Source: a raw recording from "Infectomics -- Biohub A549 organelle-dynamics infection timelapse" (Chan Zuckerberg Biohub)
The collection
Live human A549 lung adenocarcinoma cells carrying a fluorescent organelle reporter are filmed on Mantis, a combined label-free and light-sheet microscope, under three conditions: uninfected, Zika virus (MOI 5) and dengue virus (MOI 5). It was made to record organelle dynamics during infection. With this marker there are 30 fields: 12 uninfected, 12 dengue and 6 Zika.

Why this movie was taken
It is one dengue field (MOI 5, well B2), not selected for what it shows, so it may be uneventful. Top panel: green = SEC61B, endoplasmic reticulum. The archive lists a magenta viral sensor, but this well shows only background there, so no channel tells which cells are infected. Bottom panel: label-free phase of the same field, one plane. 50 frames, 30 min apart, from 4 h to 28.5 h after infection (taking the archive's time as that of the first frame); 0.170 µm per pixel. Fluorescence is a projection that may not span the cells' full depth, shown at fixed contrast with gamma 0.7; the brightest parts can saturate. Bleaching, drift and focus are uncorrected. Other fields of this well may show the same cells.

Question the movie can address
Do ER signal and distribution, cell shape, and cell number or behaviour change over this period in a dengue-exposed well, and if so how and when?

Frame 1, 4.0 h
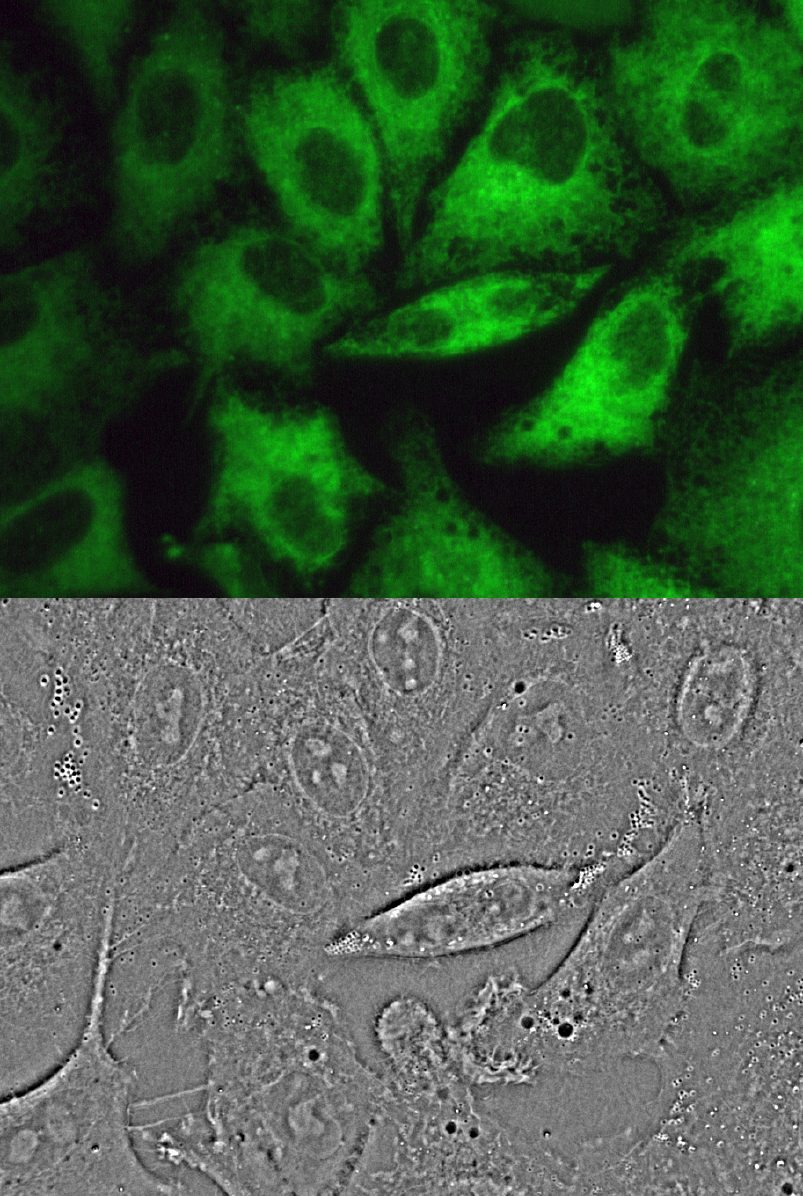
These A549 lung epithelial cells carry SEC61B, a subunit of the translocon through which new secretory and membrane proteins enter the endoplasmic reticulum, so the reporter traces ER membrane. Normally this membrane is continuous with the nuclear envelope, densest near the nucleus and finer toward the edge. Dengue depends on it: in other work, its polyprotein is translated at the ER, viral RNA is copied in invaginations of ER membrane, and new virions bud into the lumen. The movie asks whether that burden visibly reorganises the ER or changes cell shape, number or behaviour.

At 4 h, known timing puts infected cells at entry or early translation, but nothing here identifies them. The ER still looks ordinary, filling the cytoplasm, rimming dark nuclei and thinning into a peripheral network, with no obvious compact perinuclear mass. Its brightness varies between cells, probably through reporter expression and cell thickness. Small holes in the ER of some cells are probably vacuoles or lipid droplets, since phase shows round bodies there. The cells are mostly spread, with clear nucleoli and some open substrate between them; ruffled margins beside one gap suggest active protrusion. One thicker, spindle-shaped cell encloses two nuclear shadows, suggesting it is binucleate or a recently divided pair.

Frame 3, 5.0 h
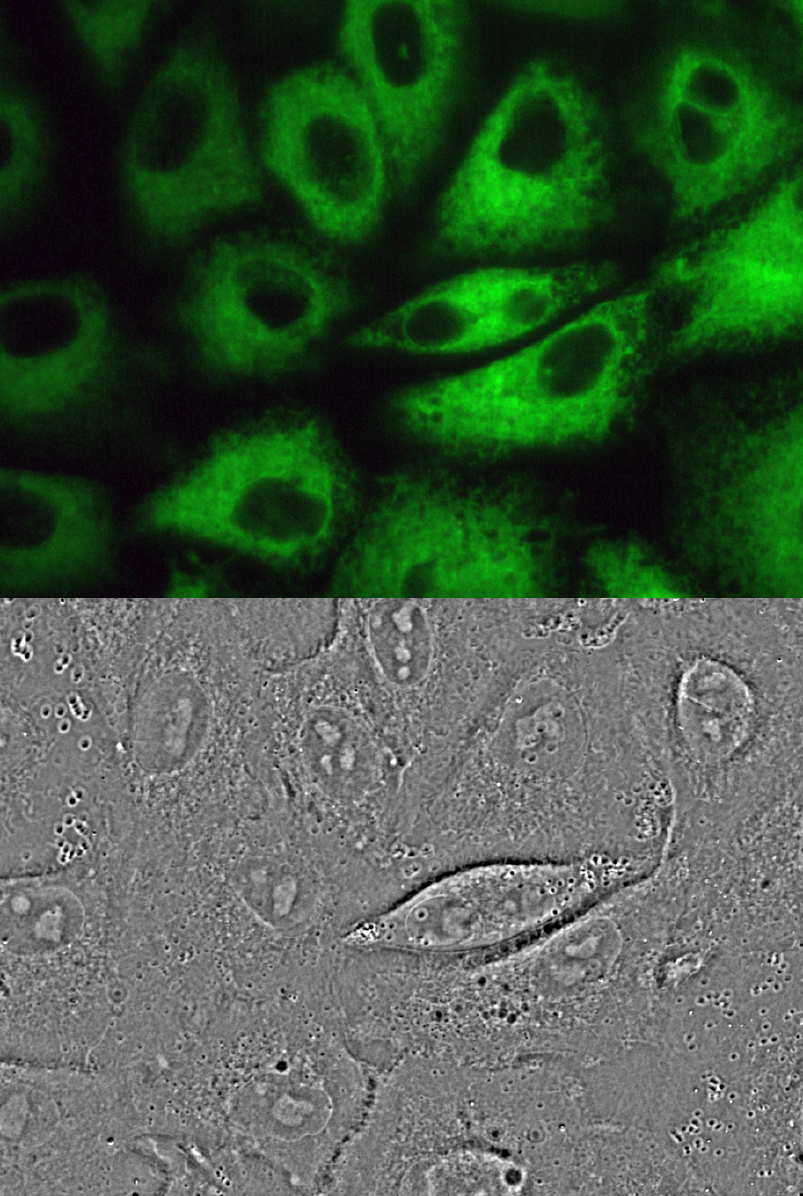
The A549 cells are crawling and closing the open substrate, while the ER keeps its ordinary layout. The cell beside the spindle-shaped one swings round within the first half hour and extends along its flank, carrying its ER and vacuoles with it. The ruffles in the gap shift by 4.5 h and are largely gone there by 5.0 h, as would follow if actin-driven protrusions settled into flat lamellae or met neighbours. A lower cell also elongates, its ER drawn into a taper on one side.

SEC61B now rims the spindle cell's two nuclei sharply, with continuous ER and no visible boundary between them, favouring a binucleate cell without excluding incomplete separation. In another cell, an ER-positive line crosses the nuclear region in both channels, probably a deep envelope fold or two abutting nuclei.

Darker nuclei and fainter peripheral ER across many cells probably reflect a focus shift, not ER retraction. Nothing here is specific to dengue.

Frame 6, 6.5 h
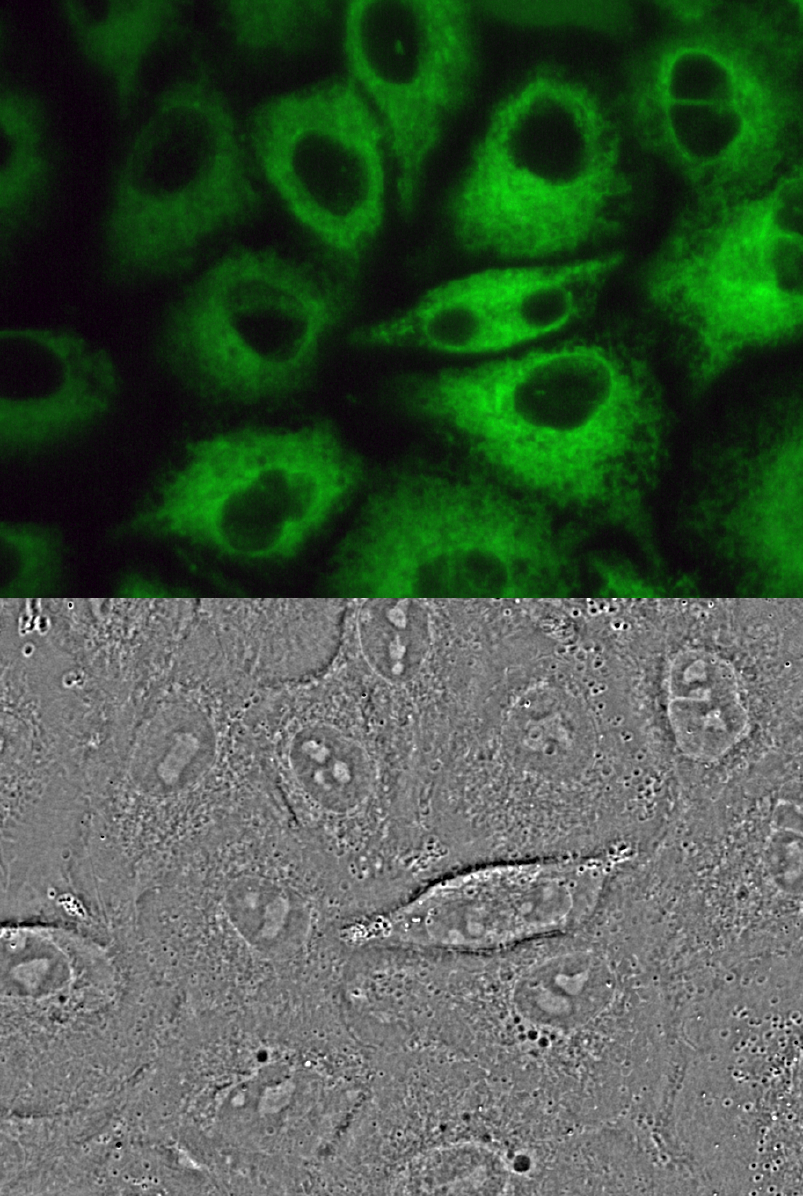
The cell flanking the spindle-shaped cell repolarises, its ER moving with it. Between 5.0 and 5.5 h it withdraws the arm it had extended along its neighbour, and the raised border there fades in phase. By 6.5 h its ER has fanned out into open space on the opposite side, leaving a taper behind, while its nucleus swings and its vacuoles lie beside it. This looks like ordinary migration, probably with actin-driven protrusion switching sides and microtubules and ER following.

The spindle cell still holds two nuclei in continuous ER with no furrow, strengthening the binucleate reading. In the other cell, the ER-positive partition turns together with the nuclear pair and has nucleoli on both sides, which favours abutting nuclei over a fold. The lower cell's nucleus becomes more deeply notched, with ER filling the cleft.

No cell visibly divides or dies, and no compact perinuclear ER mass appears. An early infection could still be present without altering the ER at this scale.

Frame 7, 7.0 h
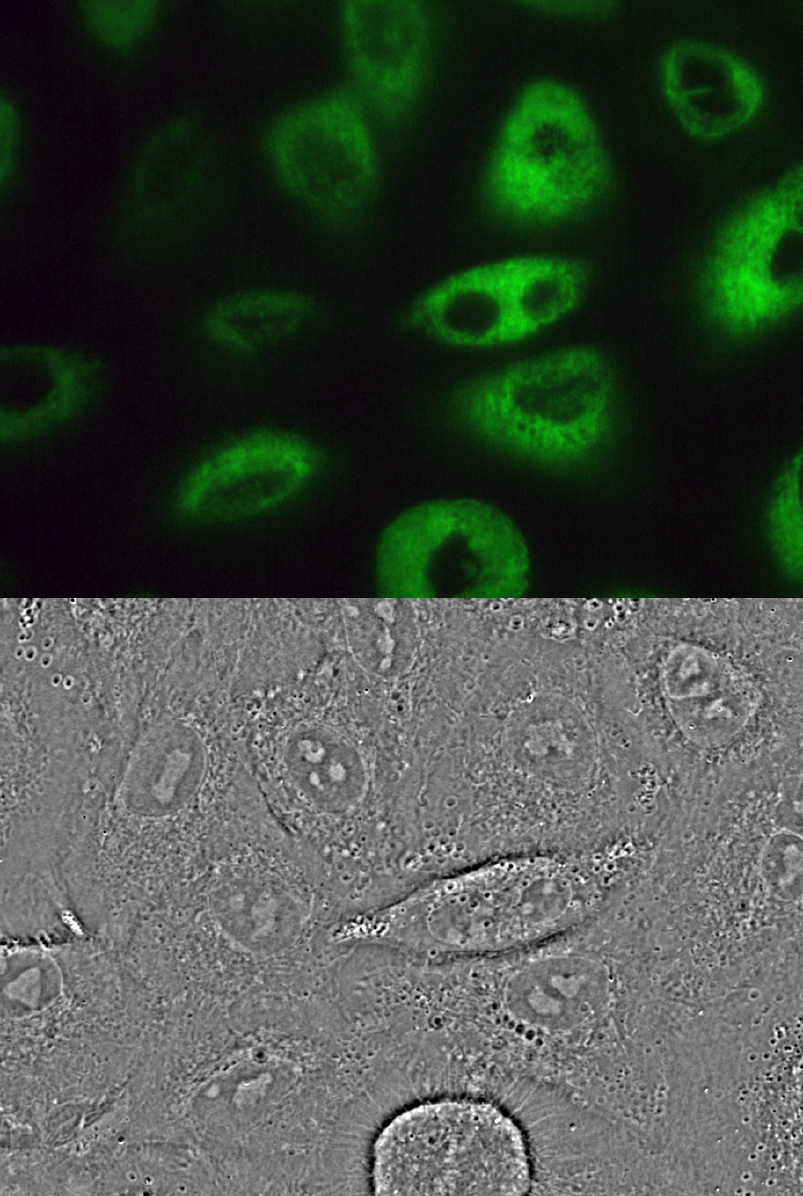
The spread cell at the lower edge has rounded up within half an hour, almost certainly to enter mitosis. Phase shows a thick, smooth-edged body with fine retraction fibres radiating to its former footprint. Its SEC61B-labelled ER now surrounds an irregular cleared centre rather than a smooth nucleus. In other dividing cells, cortical actomyosin and osmotic swelling drive rounding while focal adhesions loosen; the nuclear envelope then breaks down and the spindle region largely excludes ER. The lack of blebs or fragmentation argues against death, but division will be the test.

Elsewhere, the ER seems to shrink toward the nuclei, yet phase shows these cells still spread, so the fluorescence has probably shifted to a higher plane that misses the thin periphery. Gaps in the flanking cell's ER lie where phase shows its vacuoles. The partitioned nucleus now shows only a partial ER line within one outline, reopening the envelope-fold explanation. None of this identifies infection.

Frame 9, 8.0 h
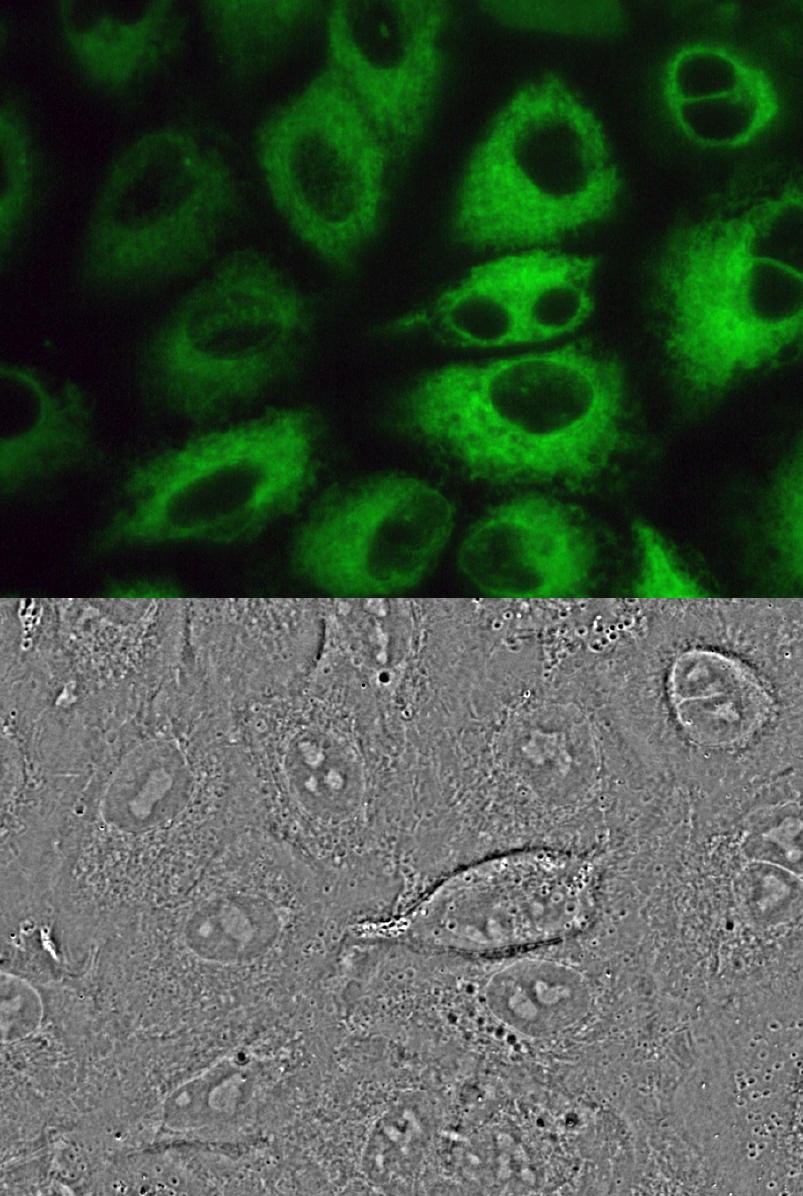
The rounded cell has divided, confirming mitosis. By 7.5 h two separate SEC61B-labelled cells occupy its place, each with a small, irregular dark nucleus, and phase shows them already flattening. From spread mother to two daughters took no more than about an hour. By 8.0 h their nuclei have enlarged behind ER-positive rims and contain several irregular nucleoli, as expected when ER membranes reseal around chromatin, nuclear import resumes and nucleoli reassemble. The nuclei face each other across the division plane, with most ER on the far sides. Whether or not this cell was infected, it completed division.

Peripheral ER reappears in most cells without matching spreading in phase, supporting the earlier focus-shift reading. The partition now crosses the nuclear region completely, again favouring two abutting nuclei; a right-hand neighbour shows a similar pair. The spindle-shaped cell retracts one arm and keeps a thin, ER-containing tail at the other end, probably by actomyosin contraction. No dengue-specific ER change is evident.

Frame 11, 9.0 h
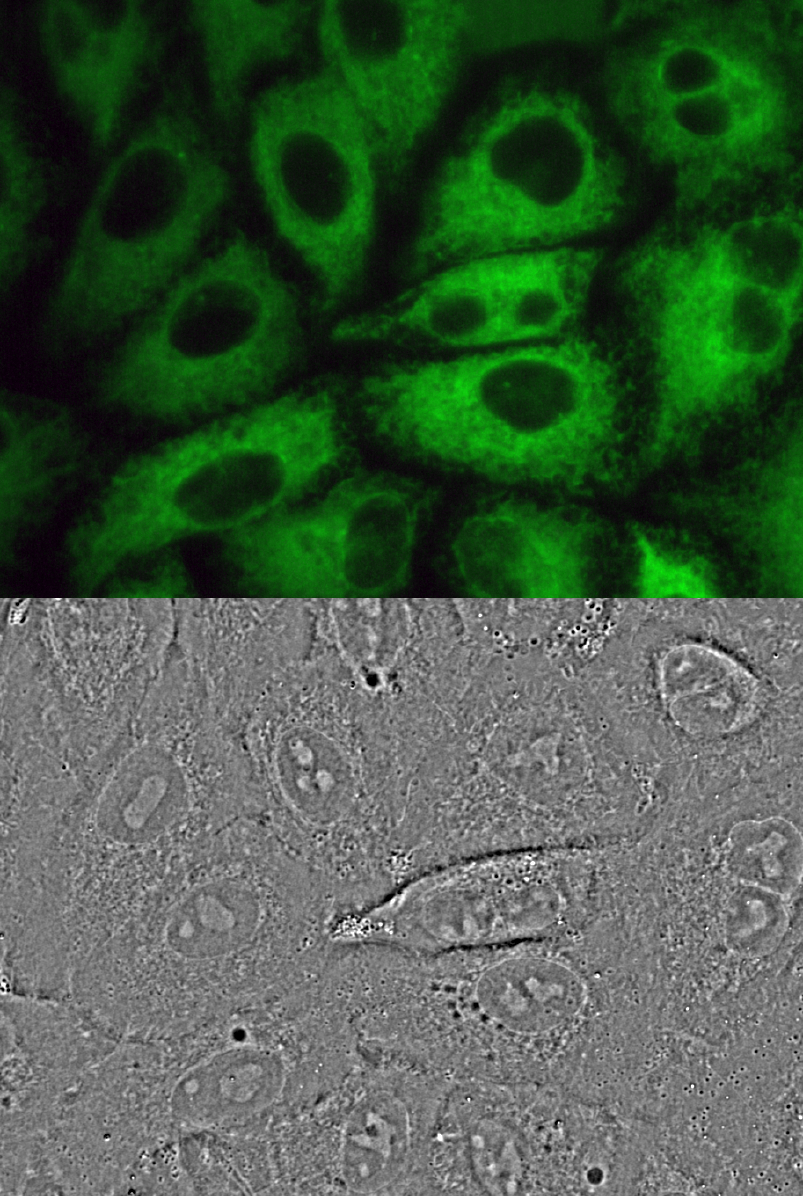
The two daughter cells are settling back into interphase. Their nuclei move apart as the cells spread. Each is now a smooth oval with an ER-positive rim and clearer nucleoli, and ER extends from one side as a broad, dimmer sheet, probably because the flattening cells have less ER depth. This fits the usual post-mitotic recovery, as adhesions rebuild and microtubules draw ER outward.

The spindle-shaped cell lengthens between its neighbours: its tail fills out with reticular ER and granules by 9.0 h, while its other end draws into a thin margin. Its two nuclei stay in shared cytoplasm with no furrow.

In the partitioned cell, the single ER line becomes a broader band between two separate nuclear profiles, strongly supporting paired nuclei over a fold.

The wider ER fields and cleared nuclei elsewhere probably reflect a lower focal plane, since phase outlines barely change. No further division, death or compact perinuclear ER mass is visible.

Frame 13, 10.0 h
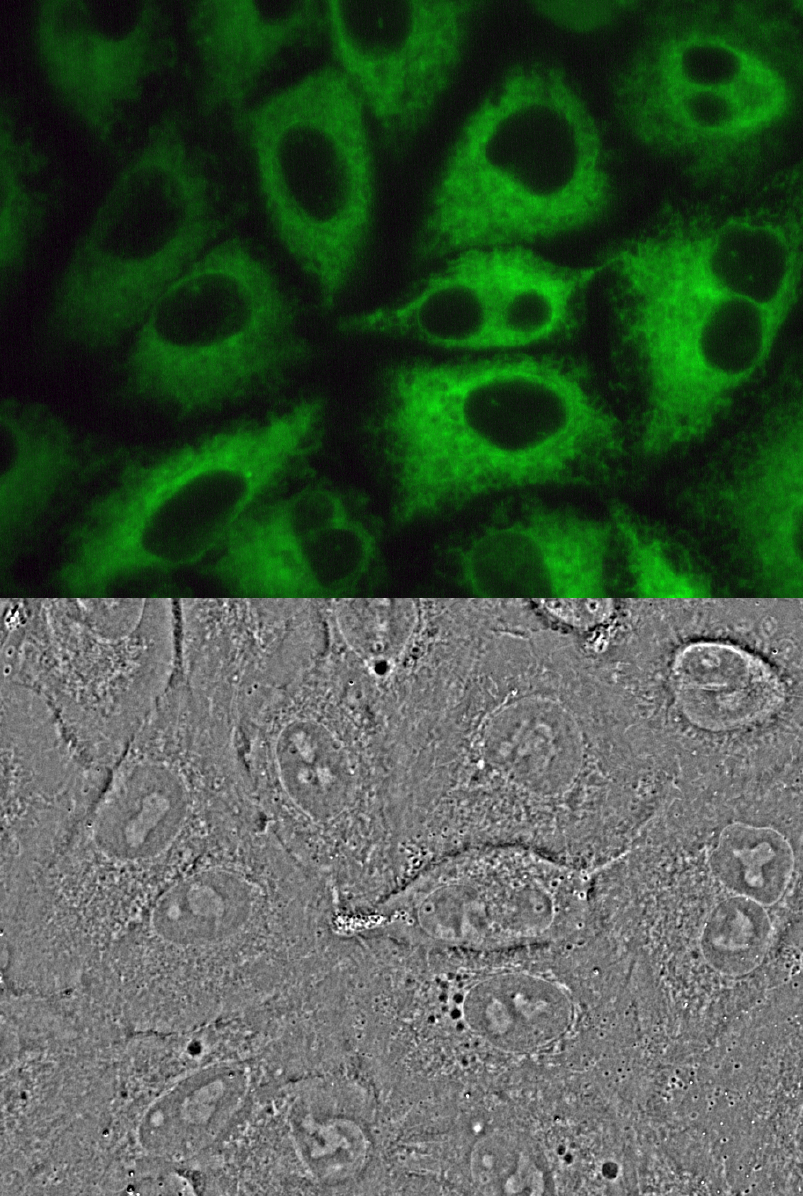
The spindle-shaped cell is pulling in its ends. Its body becomes shorter and broader by 10.0 h, while its broad front collapses into a thin, ER-containing strand reaching toward the paired-nucleus neighbour and its opposite tail thins. Both ends look like adhesions holding as actomyosin contracts the cell, though a fine exploratory process is also possible. Below it, the flanking cell's ER broadens downward. A cell at the lower edge sends out a narrow ER-filled process by 9.5 h, then spreads into a dimmer, more reticular sheet.

The right-hand neighbour now shows two complete nuclear rims meeting at a narrow contact, each enclosing nucleoli, strongly supporting two nuclei. One daughter cell gains a small ER-rimmed compartment beside its nucleus, possibly an envelope lobe or micronucleus, although an out-of-plane fold could look similar.

The upper binucleate cell looks thicker in phase, but two distinct nuclear rims persist, so mitosis is not evident. No dengue-type ER mass or death is visible.

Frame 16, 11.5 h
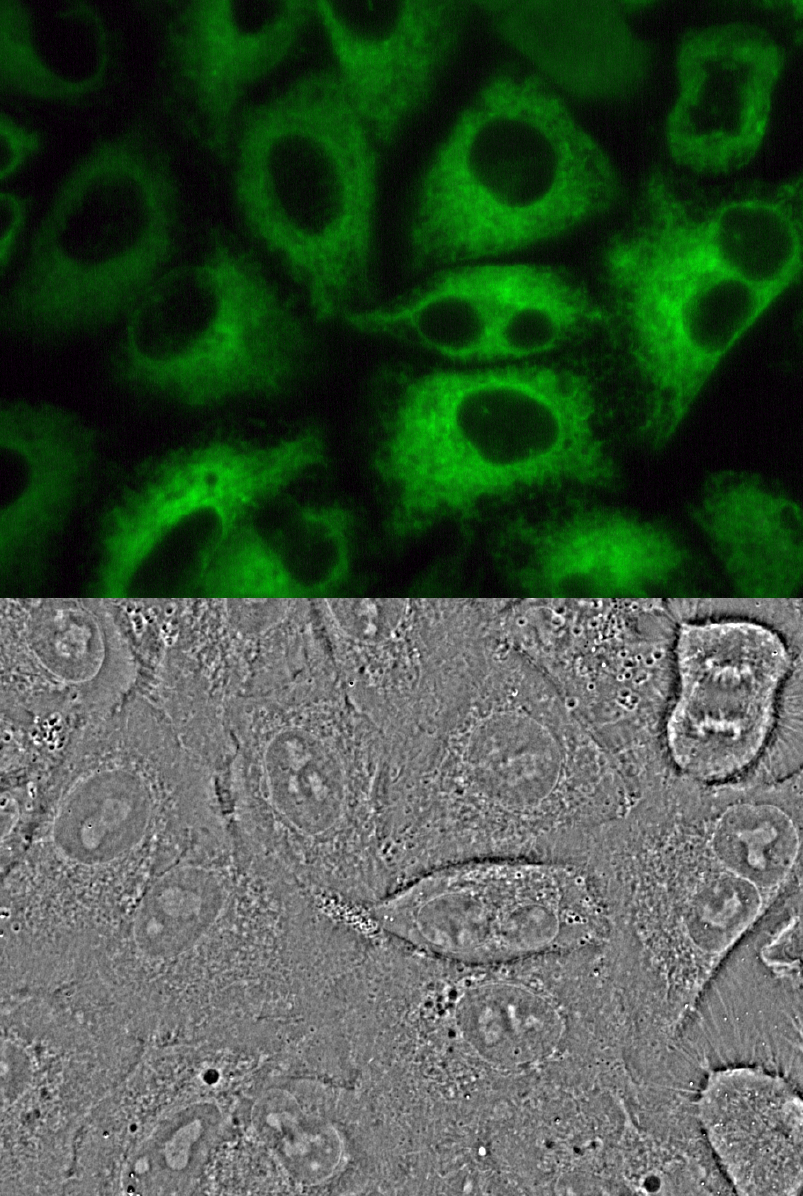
The upper binucleate cell enters mitosis. It keeps two rimmed nuclear profiles at 10.5 h. By 11.0 h its margin has drawn in to a smooth disc, its nuclear outlines and nucleoli are gone, and SEC61B-labelled ER has invaded the nuclear region until only two small clearings remain, as expected after envelope breakdown. By 11.5 h it is tall and waisted, with two parallel chromosome plates in phase and ER around one cleared centre: late anaphase, with cleavage probably starting. If both nuclei were truly separate, their chromosomes probably pooled on one bipolar spindle, leaving only one plate for each daughter, likely with extra ploidy.

At the left edge, a rounded cell with retraction fibres gives way to two small ER-rimmed profiles, probably daughters. At the right edge, another cell rounds by 11.0 h and may have divided partly out of view. Its withdrawal exposes substrate, where the right-hand neighbour's border becomes straight and ER-lined, suggesting actomyosin tension.

The spindle cell loses its strand by 10.5 h but remains binucleate. Proliferation continues without a visible dengue-type ER mass.

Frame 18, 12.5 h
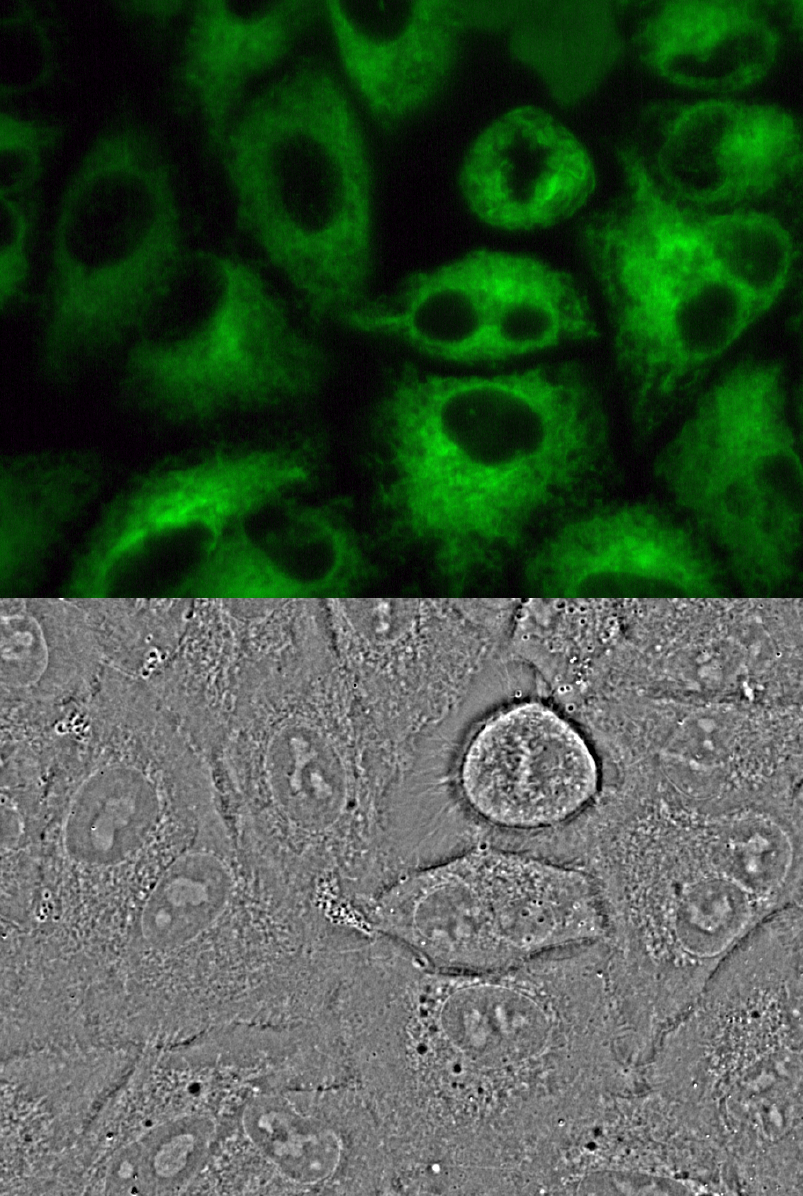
The upper binucleate cell completes division, while the cell directly above the spindle-shaped one enters mitosis. The binucleate cell's two daughters are separate and flattening by 12.0 h. Each has a single lobed nuclear space edged by ER, as when envelope membrane seals around uneven chromosome masses. By 12.5 h the lower nucleus is a smooth oval while the upper remains crescent-shaped. This fits one pooled chromosome set per daughter, although ploidy is unmeasured.

The second cell is still spread, with an intact round nucleus, at 12.0 h. Half an hour later it is rounded, with retraction fibres over vacated substrate and a chromosome band across its middle, probably a metaphase plate. Its SEC61B-labelled ER forms curved layers around the cleared spindle region, as in other mitotic cells.

The lower right-edge cell, probably a daughter, spreads into the gap, and its paired-nucleus neighbour's straight, ER-lined border softens, consistent with tension easing. No dengue-type ER mass or death is evident.

